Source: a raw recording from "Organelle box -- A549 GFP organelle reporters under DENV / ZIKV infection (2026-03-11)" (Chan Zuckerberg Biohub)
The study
Live A549 human lung adenocarcinoma cells, each well carrying one GFP-tagged organelle marker, were imaged in 3D every 6 hours on a spinning-disk confocal, either uninfected (two replicate wells) or infected with Dengue or Zika virus. The collection allows organelle markers to be compared across these conditions.

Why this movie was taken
It is one uninfected control field, from well B5, among 35 listed fields with this marker (17 uninfected, 9 Dengue, 9 Zika). It was not chosen for what it shows and may be uneventful. Left panel: GFP-tagged EDC4, a marker for P-bodies, as a maximum projection that may not span the whole cell depth, shown with gamma 0.7; the brightest parts can saturate. Right panel: label-free phase of the same field, one plane. Both are grey. Scale 0.353 µm per pixel. There are only 4 frames, at 0, 6, 12 and 18 h after the first frame, so cells can move, divide or detach unseen between them. Display contrast is fixed; bleaching, drift and focus are not corrected. No virus was added to this well. The machine-predicted nucleus and membrane channels are not shown.

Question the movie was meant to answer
How do the EDC4 signal and the cells' number, shape and arrangement compare across 18 h without infection, as a reference for the infected wells?

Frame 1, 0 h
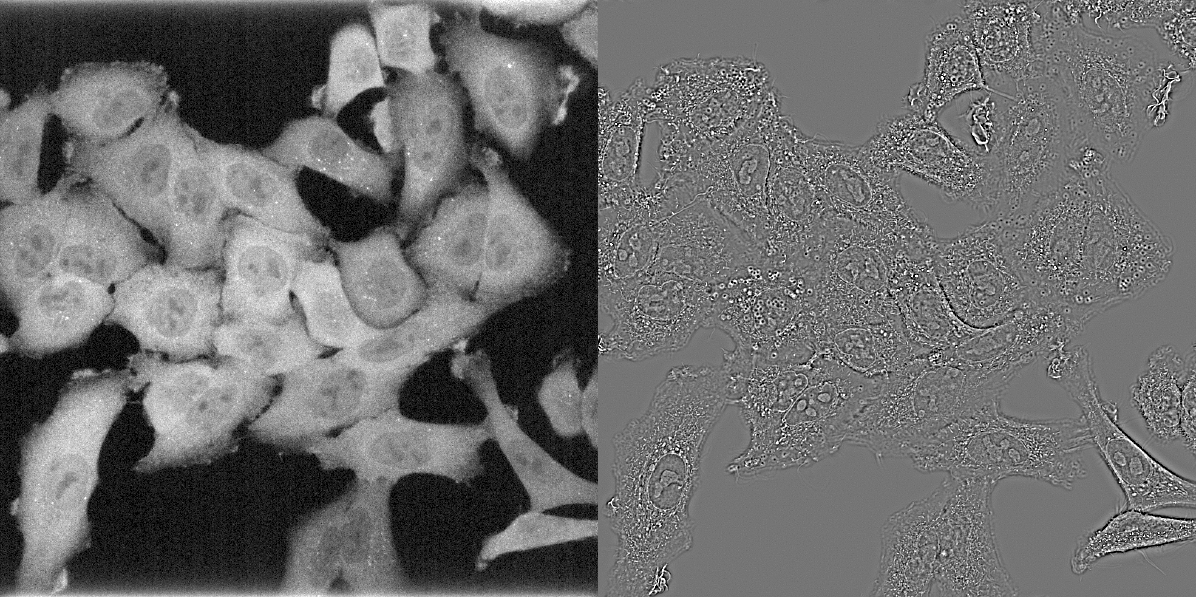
These A549 cells, a lung adenocarcinoma line that keeps an epithelial habit, carry GFP on EDC4, a scaffold of the mRNA decapping machinery. From other work, EDC4 is thought to hold the decapping enzyme DCP2 together with its regulators and is a core part of P-bodies, condensates of decay factors and translationally repressed mRNAs (PMC13103063). These exchange with a soluble cytoplasmic pool and change with translation, stress and the cell cycle. Flaviviruses can disturb them, so this virus-free field shows how much the marker and the cells vary on their own over 18 h.

At the start, the cells form a loose, subconfluent island with open spaces to grow or migrate into. Most are spread and polygonal, with ruffled free edges, while a few outlying cells are elongated and joined to neighbours by thin processes. Phase shows intact nuclei with prominent nucleoli and granular, vesicle-rich cytoplasm; no cell is clearly in mitosis.

Most of the EDC4 signal is diffuse in the cytoplasm, but small puncta, probably P-bodies, stand above noise, averaging about one per cell and shared unequally. One cell bordering the upper opening holds roughly ten around its nucleus, a few others have small clusters or one bright body, and many show none. Fainter P-bodies would be lost in the diffuse pool. Nuclei are only slightly dimmer and nucleoli darker still, so some signal is probably nucleoplasmic, although projected cytoplasm and autofluorescence may add to it. Brightness differs between neighbours, reflecting expression, cell thickness or both.

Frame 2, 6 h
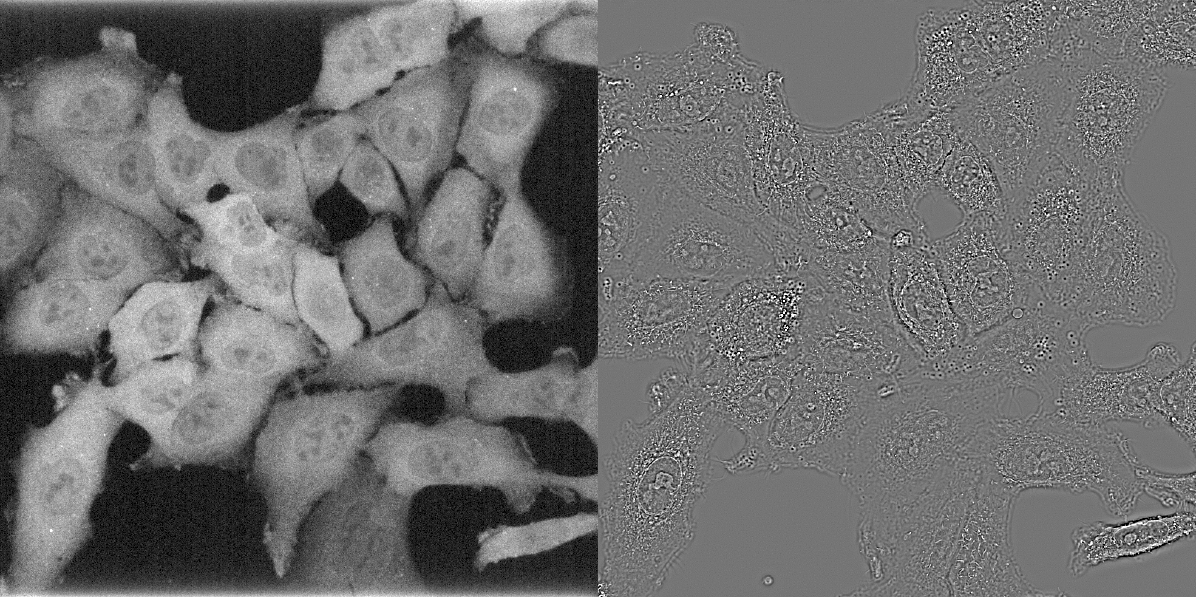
EDC4 puncta have become much scarcer across the island: at 0 h they clearly outnumbered noise, and now few rise above it. The diffuse signal fell only about a tenth, and an overall dimming of that size would not remove so many, so P-bodies have probably dissolved or shrunk below detection, although some may have left the imaged depth. Release of mRNAs back into translation as cells settle is one possible cause, but nothing here reports it. The short cluster in one central cell has given way to an isolated spot, while one cell at the island's outer flank keeps a single bright body beside its nucleus. Nucleoli still exclude EDC4.

The island is also rearranging by migration and spreading while staying connected. Cells around the upper opening have moved inward and shrunk it from about 560 to 310 µm², and the borders of openings lower in the island have shifted. The two compact cells at the upper edge appear to have flattened against each other. A neighbouring pair that shared a tight border has partly pulled apart, leaving a cleft crossed by fine strands, probably remaining adhesions or retraction fibres. Actin-driven protrusion and junction turnover would explain this without any injury. Two small adjacent cells with few puncta now lie beside the upper opening, where the puncta-rich cell was. They could be its daughters, since P-bodies disassemble in mitosis and daughters carry fewer than the mother (PMC3534667), but no mitosis was caught and migration could also have placed them there.

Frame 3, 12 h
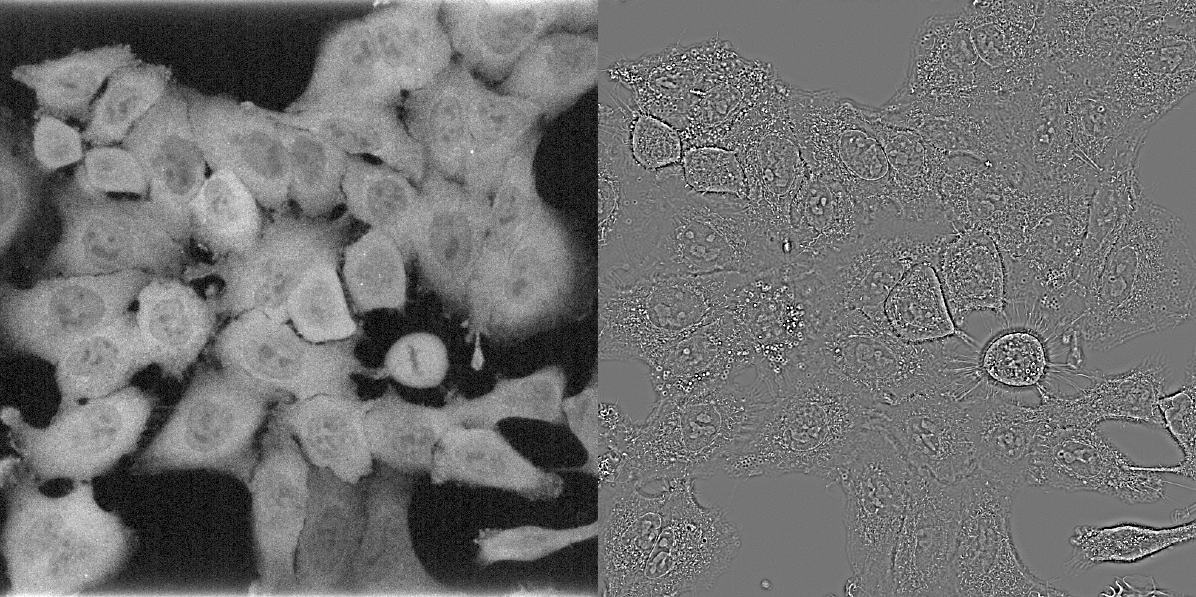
One cell has entered mitosis and reached metaphase. It has rounded up among its neighbours to about 20 µm across, leaving retraction fibres that radiate to the substrate, and its chromosomes form a narrow plate seen edge-on that excludes EDC4. It is probably the spread cell that lay there at 6 h, since rounding would open the new gap around it. With the nuclear envelope broken down, EDC4 fills the rest of the cell almost evenly. No clear puncta remain, consistent with the P-body disassembly reported in mitosis for several markers including EDC4 (PMC3534667), but puncta are too sparse in this field to demonstrate it.

Two small, compact cells now sit side by side at the upper left of the island, probably recent daughters whose division fell between frames. Elsewhere, migration and spreading have nearly closed the upper opening, leaving small gaps, and the cleft between the separated pair is largely gone, favouring junction remodelling over damage. Interphase EDC4 remains mostly diffuse, and puncta stay as scarce as at 6 h. The exceptions are a few in one compact cell near the mitotic one and a single bright body in a spread cell at the island's outer flank. That body may be the one seen in this part of the island earlier, which would make it unusually long-lived.

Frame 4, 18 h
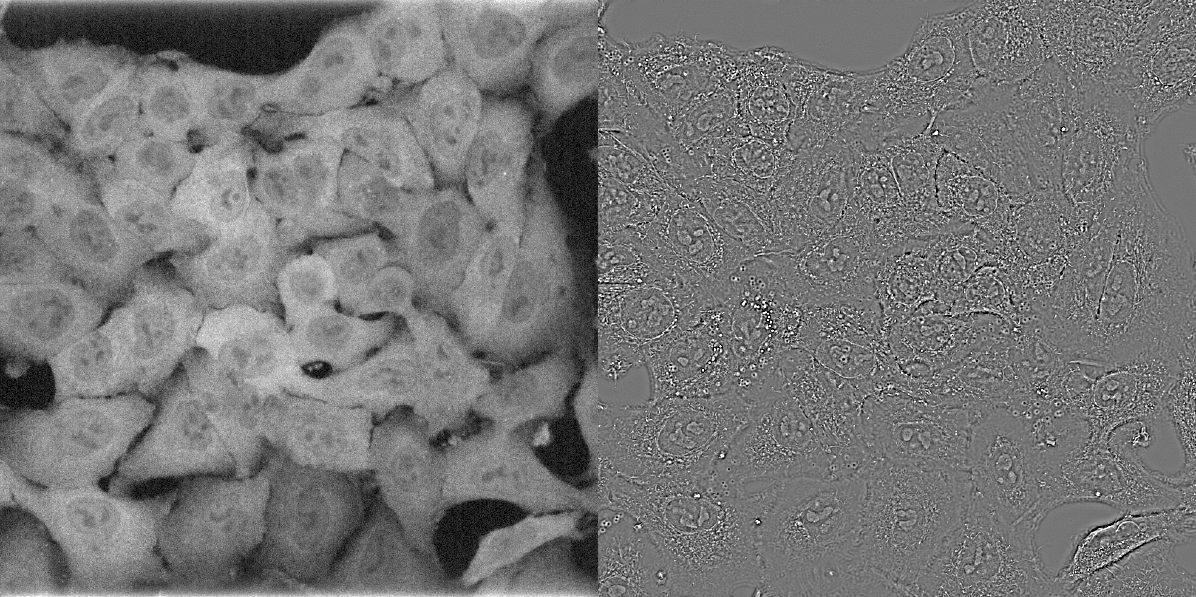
The A549 island has become a nearly continuous sheet as division and spreading filled the openings between cells. The metaphase cell has left mitosis: no rounded cell or chromosome plate remains there, and flat interphase cells with nuclei and nucleoli cover the gap it had opened. Two neighbouring nuclei there could belong to its respread daughters, but anaphase and cytokinesis fell between frames. The two small, rounded interphase cells just above are alternative candidates, or they may descend from the compact pair seen there at 12 h.

Cells have also spread or migrated across much of the lower opening, and the upper margin has become smoother and more continuous, leaving only scattered gaps. More cells now share the field, probably through both proliferation and movement into view; there is no sign of widespread loss.

EDC4 remains mainly diffuse, still dimmer in nucleoli and variable between neighbours. The puncta in the compact cell are no longer evident, and one bright body in a cell at the outer flank is the only punctum clearly above noise. Thus, uninfected cells divide and approach confluence here while detectable P-bodies dwindle rather than accumulate, though faint or out-of-depth bodies could be missed.

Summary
These A549 cells form an adhesive epithelial island that expands by migration, spreading and division. At 0 h the island was loose, with open spaces and a few elongated outlying cells. By 6 h cells had shifted their borders and narrowed the upper opening, while one neighbouring pair had partly separated. At 12 h that cleft had largely closed, two compact cells suggested a recent division, and one cell was in metaphase, rounded and held by retraction fibres. By 18 h no metaphase figure remained, and flat interphase cells made a nearly continuous sheet.

EDC4, a decapping scaffold, exchanges between soluble cytoplasm and P-bodies, as known from other work. Here it stayed mainly diffuse and dim in nucleoli, while its small puncta, detectable at 0 h in many cells, became scarce by 6 h and stayed so. In the metaphase cell it filled the cytoplasm around the chromosome plate. The cells thus closed their sheet while detectable P-bodies declined, although the events linking the 6 h snapshots went unseen.

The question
The movie answers this partly. Cell number rose, by rough eye count of nuclei from the low thirties at 0 h to about 50 at 18 h, including partly visible cells, a few possibly binucleate ones and likely entrants. Cells went from a loose island covering about 60% of the field (0 h) through closing gaps and a mitosis (12 h) to over 80% cover (18 h), without widespread loss. Diffuse EDC4 dominated all four frames, varied between neighbours and dimmed by about a tenth. Bright puncta numbered 53 at 0 h and then 20, 13 and 5, where noise alone should give roughly 11 to 17, so only the 0 h excess and its loss are secure; absolute numbers are not. Three other uninfected fields, from this well and the replicate well, also lost puncta over 18 h, most steeply in the first 6 h, but less completely. Infected wells therefore need time- and density-matched comparison, because a fall in puncta is not by itself a viral effect.

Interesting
1. Puncta are most frequent at 0 h and fall early, in this field and in three other uninfected ones. P-bodies might dissolve as cells recover from handling or crowd together. Dimming alone is unlikely to explain it, but selective bleaching or a shift in imaged depth could contribute. Confidence is good for the decline and low for its cause. Counting puncta through full stacks at several seeding densities, with a delayed-start control and endogenous DCP1A staining, would test it.

2. A cell packed with large, phase-conspicuous vesicles occupies a similar place in the left-centre of the island in all frames. It could be one cell retaining lipid droplets, lamellar bodies or vacuoles. The vesicles are clear, but persistence in one cell is only moderately likely at this interval. Faster tracking with neutral-lipid and lysosomal dyes would identify them.

3. Compact cells are often brighter for EDC4 than spread neighbours, notably one in the island's centre from 0 to 12 h, though the two groups overlap. Thickness, local concentration or higher expression could contribute. The association is moderately certain, its cause unknown. Normalising EDC4 to a volume dye, or measuring GFP and cell size by flow cytometry, would separate these.

